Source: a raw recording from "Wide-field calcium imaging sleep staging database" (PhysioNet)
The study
A collection of widefield GCaMP recordings from 12 mice, taken at 16.81 Hz and scored by the authors in 10 s epochs as wake, NREM sleep, REM sleep or artefact, for work on sleep staging.

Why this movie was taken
It is one minute of one recording of mouse Ms1, one of many; the minute was picked to include a change of state if there was one, not for anything seen in it. The authors' scores for the six 10 s epochs are awake, awake, NREM, awake, awake, awake (NREM 20-30 s). Single view of the dorsal cortex, front apparently up; single cells are not resolved. Grey level reports processed GCaMP signal: mid-grey baseline, white +1.0%, black -1.0%; outside the brain is also black. One contrast is used throughout. The 504 frames cover 0-60 s, about 0.12 s apart, each the mean of 2 raw frames, enlarged 4-fold. Scale not recorded. The whole-brain mean appears to have been removed, so activity shared by the whole cortex is hidden and regions can look opposed. No stimulus is mentioned. The minute may be uneventful.

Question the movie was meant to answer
How does the spatial and temporal pattern of cortical calcium signal vary over the minute, and does it differ between epochs scored differently?

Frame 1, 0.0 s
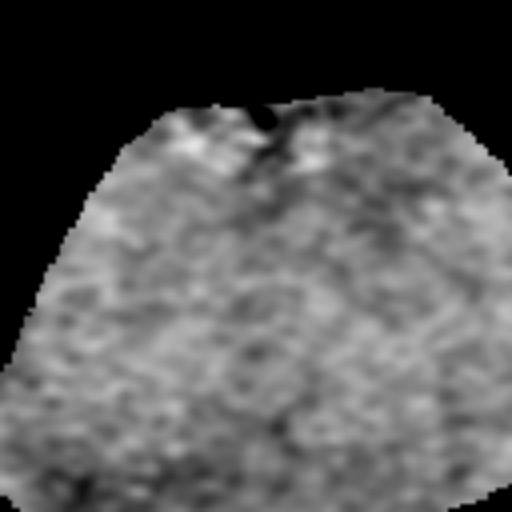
The system is the dorsal cortex of a mouse, in which populations of neurons carry the calcium sensor GCaMP. When neurons fire, calcium enters and the sensor brightens, so each point reports the summed activity of many cell bodies, dendrites and axons. Frontal and motor areas lie toward the nose, somatosensory areas further back and to the sides, and visual and retrosplenial areas at the rear. Callosal fibres and shared thalamic and neuromodulatory input couple matching areas in the two hemispheres. In other work, waking cortex shows faster, more local activity, while NREM neurons alternate between firing and silence in slow waves that spread across areas. This minute tests whether the pattern changes around the one epoch scored NREM.

At the start, in a wake epoch, most of the cortex sits near baseline with a fine, weak mottle and no broad wave. The frontal cortex stands out: patches on both sides of the midline are above baseline, while the posterior margin is below it. This may be paired frontal activity, but the dark strip between the patches probably follows midline vessels, so blood or movement could contribute. With the whole-brain mean removed, the posterior dip may be only relative, and a global rise would be invisible.

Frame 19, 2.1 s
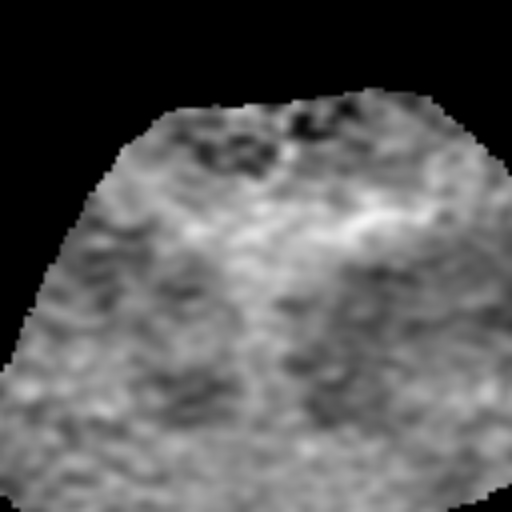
The waking cortex has moved from near-uniform activity to a bilateral pattern that reorganises within a second. From about 0.4 s, lateral cortex, probably somatosensory, sinks below baseline in one hemisphere. At about 0.95 s motor cortex on both sides joins it in a sharp dip of about 0.4-0.5%, but is back at or above baseline by 1.3 s. The somatosensory low outlasts it, and by 1.1-1.8 s the other side has a weaker matching dip, while tissue along the midline is relatively raised. Then, between 1.8 and 2.1 s, a band of probable motor cortex brightens across both hemispheres, continuous with the midline strip. Such near-simultaneous change on both sides would fit callosal coupling or shared thalamic input, perhaps around a movement, but no behaviour is recorded here. The dips may be reduced firing, or merely less activity than the subtracted mean; the paired one is so brief that a hidden whole-cortex rise could produce much of it.

The extreme frontal pole flips from patchy to strongly bright at the midline and then to dark, in small, sharp-edged spots. This weakens my earlier reading of paired frontal activity: vessels or motion at the window edge are likelier. The posterior dip has also faded, so it was transient.

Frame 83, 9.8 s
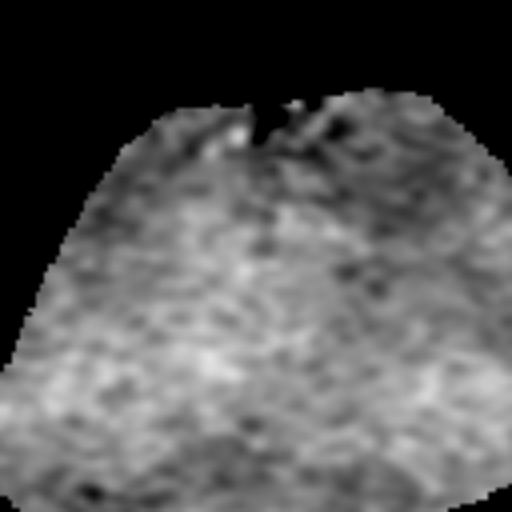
Waking frontal and motor cortex surges on both sides for about three seconds, then gives way abruptly to a posterior-high balance. A brief disturbance comes first: at 4.2-4.5 s sharp dark and bright bands appear at the posterior margin while frontal cortex dips, as a small brain displacement during a movement would look. From 5.0 s motor and frontolateral cortex rise together, reaching about 0.5-0.7% on both sides at 5.2-5.5 s. They stay raised to 7.6 s, more strongly in the hemisphere whose lateral, probably somatosensory, cortex is low throughout. The surge eases by 8.5-9.3 s. Between 9.4 and 9.7 s frontolateral cortex then falls to nearly 0.4% below baseline on both sides, as parietal to probable visual areas become relatively raised.

A surge so soon after the disturbance would fit movement-related activity; in other mice, facial movements raise motor and somatosensory calcium signal during wakefulness [PMC9653484]. Behaviour was not recorded here, so this remains a guess. With the mean removed, falling motor activity and rising posterior activity cannot be separated, but a reversal within about 0.3 s is too quick for slow blood-volume change to be its main cause.

The hemispheres match well in motor cortex but not behind it, so common input cannot explain everything. The posterior-margin dip returns from about 5 s, so it recurs rather than being a single transient, as I implied; vessels there may contribute.

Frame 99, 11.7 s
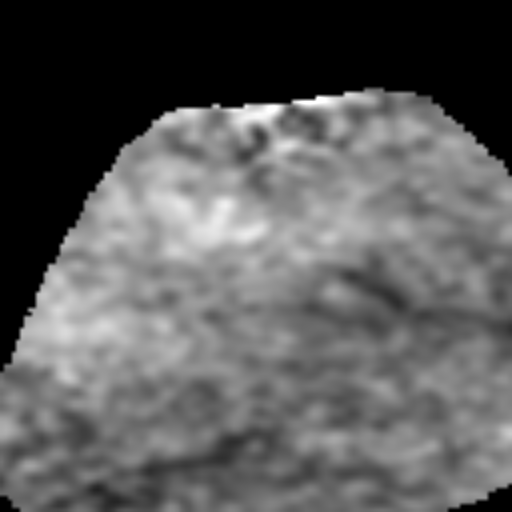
Waking cortex undoes its frontal-low, posterior-high balance within about a second, and the two hemispheres do so differently. Frontal cortex is still below baseline at 10.4 s but near or above it by 10.7 s. In one hemisphere the posterior cortex, probably visual, sinks as this happens, while medial motor or somatosensory cortex stays mildly raised, and by 11.7 s probable motor and lateral somatosensory patches stand out there. In the other hemisphere, posterolateral cortex stays raised to about 11.3 s before fading, and a probable somatosensory area dips from 10.7 s. Local sensory or motor processing could produce such one-sided patches better than a common arousal signal alone, though the motor peak is seen only at the last moment and may be brief.

Thin, branching dark lines at 11.7 s look like surface vessels, so brain motion or blood signal probably contributes, as at the frontal pole, which brightens abruptly. No broad travelling slow wave is evident, in keeping with the wake score.

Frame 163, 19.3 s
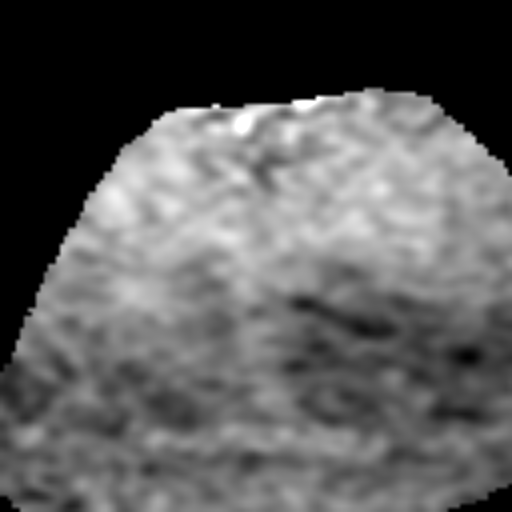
Waking cortex now produces a run of larger frontal and motor surges, most of them on both sides. The one-sided motor patch of 11.7 s peaks laterally at about 0.65% by 12.0 s and fades there by 13.0 s, but medial motor cortex takes over in both hemispheres and stays raised, near 0.5%, from 12.4 to 14.0 s. At 14.1-14.3 s sharp paired dark and bright bands cross the posterior margin and frontal cortex darkens in one hemisphere for a fraction of a second, leaving motor and probable somatosensory cortex raised mainly in the other until about 15.0 s. At 15.5 s the pattern is nearly flat. From 15.7 s frontal motor cortex rises again on both sides, peaks at 16.7-16.9 s at about 0.6-0.8%, a little higher in the second hemisphere, and is still broadly raised at 19.3 s, while posterolateral cortex is low on both sides.

The bands at 14.2 s resemble those at 4.3 s and probably mark another small brain displacement, so part of the one-sidedness at that moment may be motion. Each such event is followed within about two seconds by a frontal surge, which would fit movement-related bursts, as would local synchrony in a drowsy animal. The 12.4-14.0 s surge begins before its event, so movement need not explain them all. Such broad surges weaken my use of a quiet, local pattern as support for the wake score.

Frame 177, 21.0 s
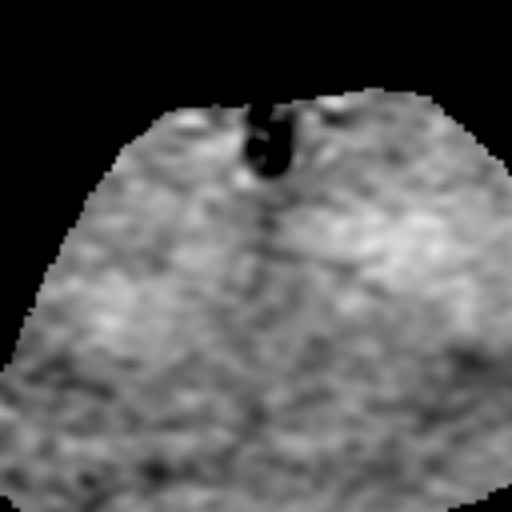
The cortex enters the NREM-scored epoch while its front-high, back-low balance is already weakening, with no abrupt switch at 20 s. Both frontal sides stay raised to about 20.2 s, then narrow to a motor, perhaps sensorimotor, patch in the hemisphere whose posterior cortex was lowest. In the other hemisphere, raised signal in probable somatosensory cortex extends toward parietal cortex by 20.4 s, then weakens, while posterior cortex returns toward baseline on both sides. This backward extension could be one slow wave spreading through corticocortical connections, but could equally be separate areas peaking in turn or a shift against the subtracted mean. One such event does not establish NREM.

From 19.6 s the frontal midline falls off the dark end of the scale, and by 20.8-21.0 s a thinner dark line runs back along the midline. That sharp, vessel-like shape suggests sinus blood volume or motion rather than silenced neurons, supporting the earlier vessel reading.

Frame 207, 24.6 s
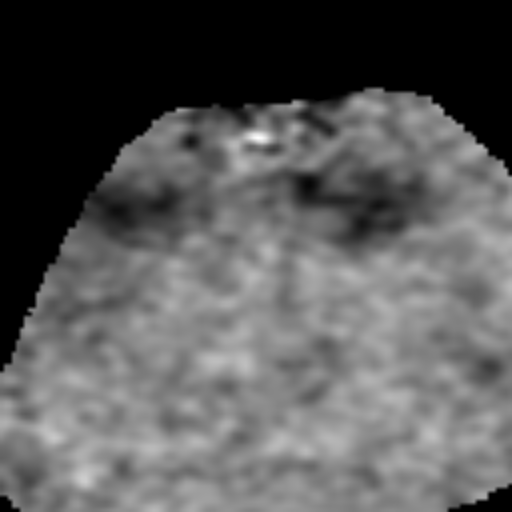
Frontal and sensorimotor cortex now swings from a matched bilateral surge to a matched bilateral dip within about two seconds. After uneven, changing patches to 22.2 s, probable motor and somatosensory areas on both sides rise abruptly by 22.4-22.5 s and stay broadly raised to about 23.0 s, with posterior cortex low. The surge fades from 23.1-23.4 s. From about 23.8 s a dip opens beside the frontal midline, mainly in the hemisphere whose sensorimotor area still stands out behind it. Between 24.4 and 24.6 s both frontolateral motor regions drop to about 0.6% below baseline, while posterior cortex has recovered.

In NREM, neurons firing together and then falling silent together, synchronised through callosal and thalamocortical loops, could produce this, so it fits the score better than the earlier single event. Symmetry alone does not mark sleep, however: the waking frontal surges of 5 and 17 s were about as well matched. The dip begins in one medial frontal area and then takes in motor cortex on both sides, perhaps a spreading silent phase, although its final drop is almost simultaneous. A movement-related burst or mean removal could mimic it, and the dip's sharp, line-like edges suggest some vessel signal. The posterior recovery I noted at 21.0 s was only temporary.

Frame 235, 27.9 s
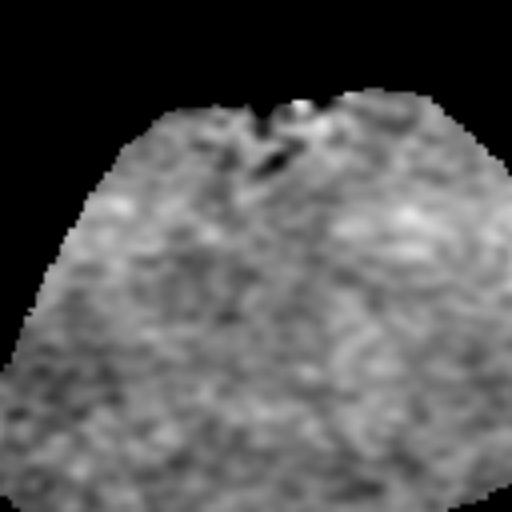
Frontal cortex dips twice on both sides within about three seconds of the NREM-scored epoch, then rebounds. The first paired motor dip stays deep, about 0.6% below baseline frontolaterally, to 25.2 s, while probable somatosensory cortex behind it is raised. By 25.5 s somatosensory cortex in one hemisphere has joined the dip, but its partner has not. Frontolateral cortex then returns close to baseline at 25.7-26.0 s, although medial motor cortex stays low. A second paired dip follows at 26.4-27.1 s, reaching back into somatosensory cortex in that same hemisphere as posterior cortex rises, more strongly in the other. By 27.4-27.9 s frontolateral cortex is at or above baseline again on both sides.

Two dips about two seconds apart could be successive slow waves. Cortical silent phases in NREM usually last a fraction of a second, however, so each dip may blend several, or reflect a slower change in excitability, blurred by GCaMP's slow decay. The waxing and waning weakens my suggestion of one silent phase spreading. Mean removal could exaggerate the front-back opposition, and the sharp-edged dark core at 25.6 s still suggests some vessel signal.

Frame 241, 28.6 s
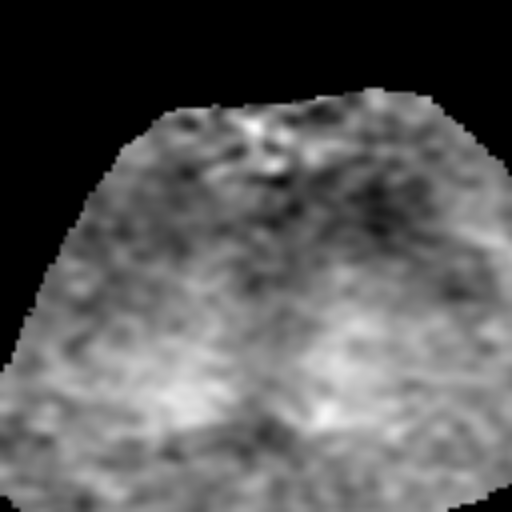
Posterior cortex on both sides of the midline becomes active together, while the frontal rebound proves brief and reverses into another paired dip. The rebound has mostly faded by 28.0 s, as matched patches emerge in probable parietal and medial visual cortex, perhaps including retrosplenial cortex. These patches persist and are strongest by 28.5-28.6 s. Motor cortex dips weakly near the midline at 28.2 s and is nearer baseline by 28.4 s. It then falls sharply on both sides by 28.6 s, deepest in the hemisphere that had rebounded most.

Because the posterior patches stay raised while frontal cortex is near baseline, they are probably not just a mirror image created by mean removal. Callosal and thalamocortical coupling could synchronise them, as in NREM slow waves, though waking cortex can also coactivate these areas. No front moves steadily between the regions. The final frontal drop takes only about 0.1 s, perhaps too fast for GCaMP decay alone, so a hidden whole-cortex rise that frontal areas did not share may deepen it.

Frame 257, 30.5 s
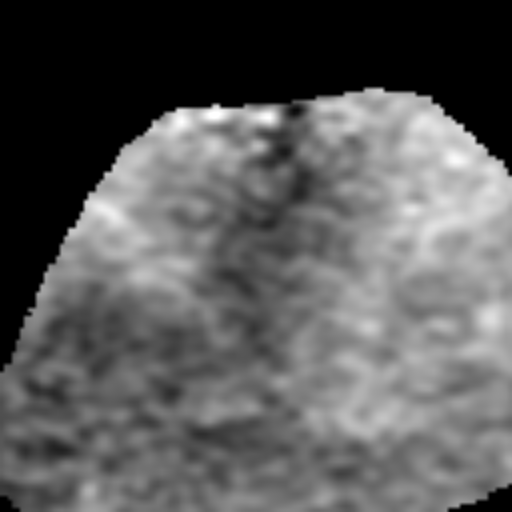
The two hemispheres drift apart as the NREM-scored epoch ends. Parietal and medial visual cortex, active as a pair at 28.6-29.0 s, stays raised in one hemisphere to 30.2 s and weakens by 30.5 s. Its partner fades at 29.2 s, partly recovers at 29.6-29.9 s, then falls below baseline. In that partner's hemisphere, a dip shifts from frontolateral cortex at 29.6 s into probable somatosensory cortex by 30.2 s and posterolateral cortex by 30.5 s, when frontolateral cortex is raised on both sides.

A silent phase passed backward through corticocortical connections, with firing resuming behind it, would fit a local NREM slow wave, and this sequence is clearer than the earlier candidates. However, a broader dip at 29.2 s complicates it, and areas dipping in turn or the subtracted mean could mimic travel. The pattern does not switch at 30 s, so the wake score has no sharp cortical counterpart here. The dark midline strip probably includes vessel signal.

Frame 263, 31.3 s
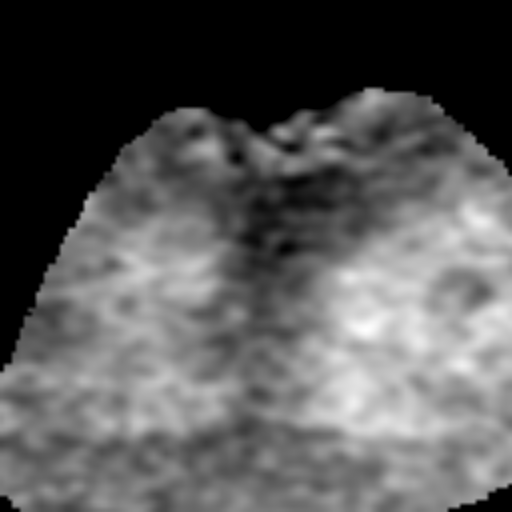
The cortex rebuilds the opposition seen at 28.6 s, medial frontal areas low and parietal areas raised, although this epoch is scored awake. Medial motor cortex falls from 30.7 s, beginning as a midline strip and widening on both sides. It is deepest at 31.1 s, reaches further sideways in the hemisphere that had stayed active, and has eased only slightly by 31.3 s. The frontolateral rise of 30.5 s is largely lost. In the other hemisphere, the posterolateral dip fades in place rather than travelling further, and matched parietal to medial visual patches stand out at 31.1 s, so the drifting hemispheres partly realign.

Callosal and thalamocortical drive could restore this pairing while medial frontal neurons quieten, perhaps as a slow wave outlasting the NREM score, since 10 s scoring is coarse. Waking activity could look similar. Mean removal may deepen the dip as somatosensory and parietal cortex brighten, and the flickering frontal pole and dark midline spots suggest vessel or motion signal.

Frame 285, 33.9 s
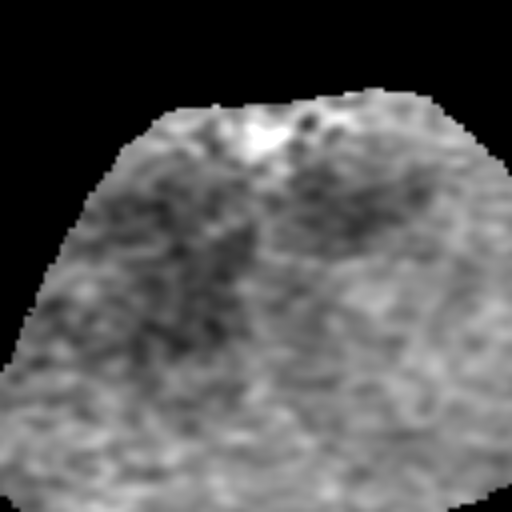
Frontal cortex settles into a prolonged low state in both hemispheres, well inside an epoch scored awake. The dip of 31.3 s, centred on the midline, spreads sideways into a paired band over probable motor cortex. It is deepest at 32.6 s in the hemisphere with the stronger parietal activity, and is still marked on both sides at 33.4 s. Raised somatosensory and parietal signal fades meanwhile, so mean removal alone probably does not produce the frontal low. By 33.9 s the band has weakened in that hemisphere, while in the other the low signal reaches back through medial sensorimotor toward parietal cortex.

Because the low is present at every sampled moment for nearly three seconds, my suggestion of a single slow wave outlasting NREM now looks unlikely. Repeated silent phases, or reduced motor drive in a still, awake animal, could explain it. The late one-sided extension appears in one sample, so spread is unproven; sharp dark cores at 31.7 and 32.6 s suggest some vessel signal.

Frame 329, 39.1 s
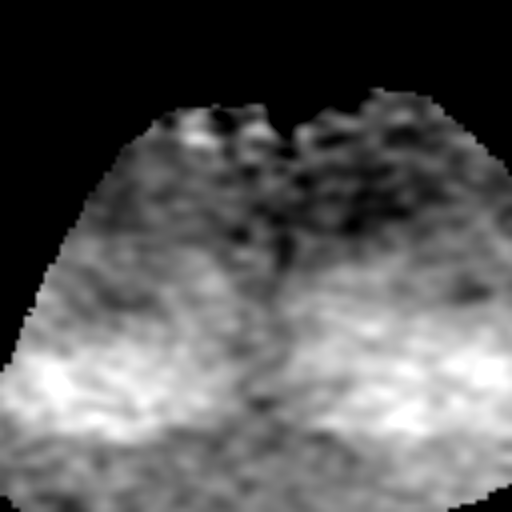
Parietal and probable visual cortex surges on both sides while frontal cortex stays low or returns low, but only one hemisphere lets go between the surges. The one-sided backward extension of 33.9 s has gone within about 0.2 s, so it was brief, and by 35.7 s the frontal low remains mainly near the midline. Within about 0.4 s, around 36.2 s, posterior cortex rises on both sides as motor cortex falls. In one hemisphere the posterior signal then stays raised, near 0.5% or above, to 39.1 s. In the other it fades from about 0.55% to 0.15% by 37.4 s, recovers partly, and jumps at 38.9-39.1 s, when both sides reach nearly 0.8%, the strongest posterior signal so far. Motor cortex deepens on both sides by 38.3 s, eases briefly, and falls again with this second surge.

Callosal and thalamocortical drive could recruit both posterior areas, in renewed slow waves or low-arousal waking activity. In other mice, waking cortex takes on a posterior-high, sensorimotor-low pattern mainly when drowsy [PMC9653484], so a drowsy animal is possible despite the wake score. Sustained activity on one side needs a local source as well. Because the frontal low flattens and returns with the posterior surges, mean removal may contribute more than I suggested at 33.9 s. The unraised midline and sharp frontal spots probably include vessel signal.

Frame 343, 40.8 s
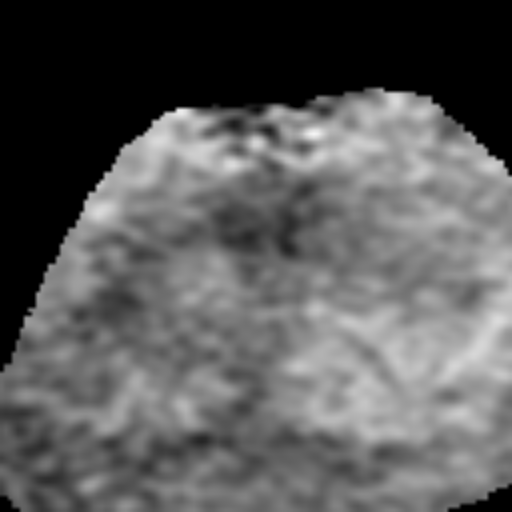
The posterior surge and the motor low peak together and release together, after which only one hemisphere keeps its posterior activity. Motor cortex is deepest on both sides at 39.2-39.4 s, while posterior cortex holds at about 0.6-0.8%. Over the quarter second after 39.5 s, parietal to probable visual cortex in one hemisphere falls from about 0.65% to near baseline and motor cortex eases on both sides. The partner drops only to about 0.45-0.5% and holds there to 40.6 s, weakening by 40.8 s. A small paired posterior return at 40.4-40.5 s, with motor cortex dipping again, is brief, and the remaining motor low is strongest near the midline. Lateral, probably somatosensory, cortex in the fading hemisphere dips at 39.6-39.9 s, then eases.

Such tightly matched timing of front and back means that mean removal, or a hidden whole-cortex change, could have shaped both, and the release is perhaps too fast for GCaMP decay alone. The difference between hemispheres cannot come from a mean subtracted equally from both. Callosal coupling therefore did not hold the two sides together, and local excitability or thalamic drive probably sustained one of them.

Small dark midline cores, and a thin parietal line at 40.8 s, suggest vessel signal or motion.

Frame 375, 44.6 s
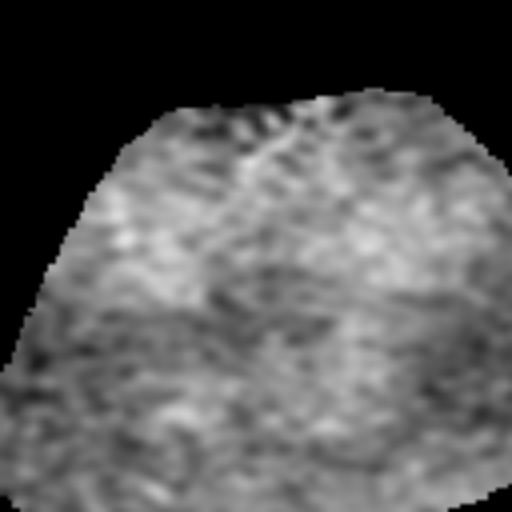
A broad low state clears from front to back over about three seconds in one hemisphere, although the epoch is scored awake. By 41.0 s the low already spans motor and lateral somatosensory cortex in the hemisphere whose posterior surge ended first, and the somatosensory part was low there before. Its deepest part shifts from motor cortex at 41.0-41.4 s to somatosensory cortex at 42.4-42.9 s, as frontolateral cortex rises above baseline. Somatosensory cortex has largely recovered by 43.8 s, while the parietal border and posterolateral cortex stay low to 44.6 s. In the other hemisphere only motor cortex dips, weakly; somatosensory cortex does not follow, and posterolateral cortex slides from raised to below baseline by 43.8-44.6 s. Motor to somatosensory cortex is then raised on both sides.

Firing therefore seems to return in sequence, frontal areas first, more clearly than a compact low travels into new cortex. Corticocortical or thalamocortical connections could pass recovering excitability between neighbouring areas. Slow waves usually cross the cortex in a fraction of a second in other work, so this roughly three-second passage better fits an infraslow fluctuation. Areas recovering in turn, mean removal or residual blood signal could mimic it. The bright, sharp-edged frontal pole at 41.4-42.1 s again suggests vessels or motion.

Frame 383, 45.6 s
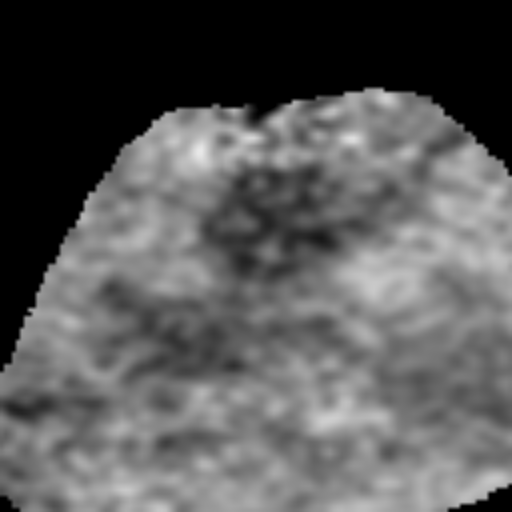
Medial motor cortex quietens again on both sides, about two seconds after the last low state left frontal areas, still in a wake-scored epoch. The dip appears near the midline at 45.0 s, widens by 45.2 s, deepens by 45.4 s and extends by 45.6 s toward frontolateral cortex in one hemisphere. Meanwhile the broad motor-somatosensory rise contracts into paired, probably somatosensory patches. One peaks at 45.0 s and has largely faded by 45.6 s; its partner becomes most compact at 45.2 s and persists, with a parietal or visual patch behind it.

Callosal or shared thalamic input could pair these patches while medial motor neurons fire less. Repeated frontal lows fit a recurring excitability cycle, though mean removal may exaggerate the opposition, and the small dark midline core at 45.4 s may include vessel signal.

The residual posterior low of the earlier event does not continue backward: posterolateral signal eases, leaving a medial parietal dip in one hemisphere. This agrees better with areas recovering at different times than with a low that travels on.

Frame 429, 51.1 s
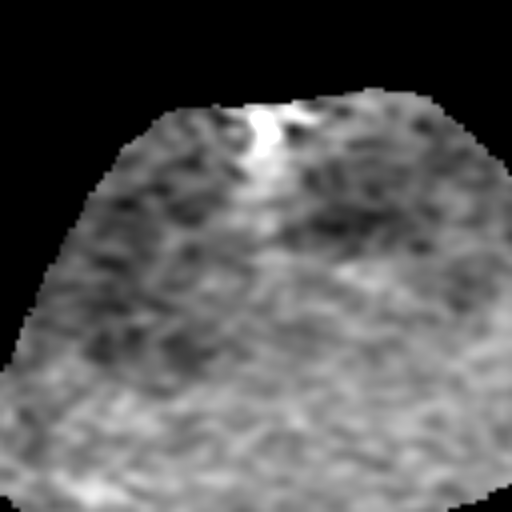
Frontal cortex enters another low state on both sides, which spreads outward and then backward in one hemisphere, although both epochs are scored awake. The medial motor dip nearly lifts at 46.5 s, deepens by 47.4-48.3 s with a strong extension into the other hemisphere, then forms a paired band by 49.5 s. By 50.0 s it reaches frontolateral cortex, and between 50.5 and 51.1 s it runs back through lateral, probably somatosensory, cortex on one side only; the other side keeps a compact motor low. This is the same hemisphere as at 41.4 s. Its posterolateral to parietal cortex is also low, separately, at 46.0-47.4 s, with a raised somatosensory area between the two lows. Sensorimotor cortex in the other hemisphere stays raised to 50.5 s, then mostly fades.

Reduced excitability could pass between neighbouring areas while sustained local drive keeps the opposite somatosensory cortex active. Here the low enters somatosensory cortex that was near baseline at 50.0 s, which supports slow travel better than the staggered recovery after 41.0 s. The separate posterior low shows that areas also dip without any frontal lead, and mean removal could still mimic the sequence. The sharply bright frontal midline at 51.1 s probably reflects sinus blood or motion rather than motor recovery.

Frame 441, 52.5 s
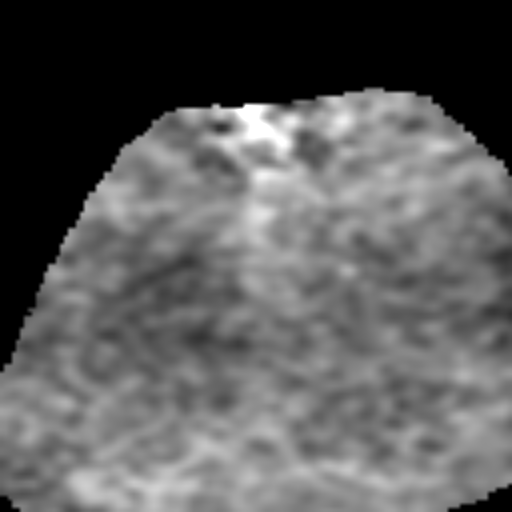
The frontal low state now ends in both hemispheres, still under a wake score, and in each the low is left behind in somatosensory cortex as motor cortex recovers. Both sides are deep to 51.5 s. In the hemisphere where the low had run backward, it concentrates in probable somatosensory cortex by 51.8 s, then extends toward the midline and parietal cortex by 52.2 s as frontolateral cortex ahead of it recovers. In the other hemisphere, motor cortex recovers from about 0.5% below baseline to baseline between 51.4 and 52.1 s, while somatosensory cortex behind it slips from near baseline to about 0.25% below. By 52.5 s frontal cortex is near or mildly above baseline on both sides, with a clear residual low behind it in one hemisphere and a weaker one in the other.

Close sampling supports a backward displacement on both sides, strong in one and weak in the other, perhaps reduced excitability passing through corticocortical connections, with firing resuming behind it. A simple swing of the front-back balance would look similar where the low is weak. Posterior cortex loses some of its raised signal at the same time, so mean removal may contribute. The bright frontal midline persists while motor cortex beside it changes, supporting a vascular or motion source.

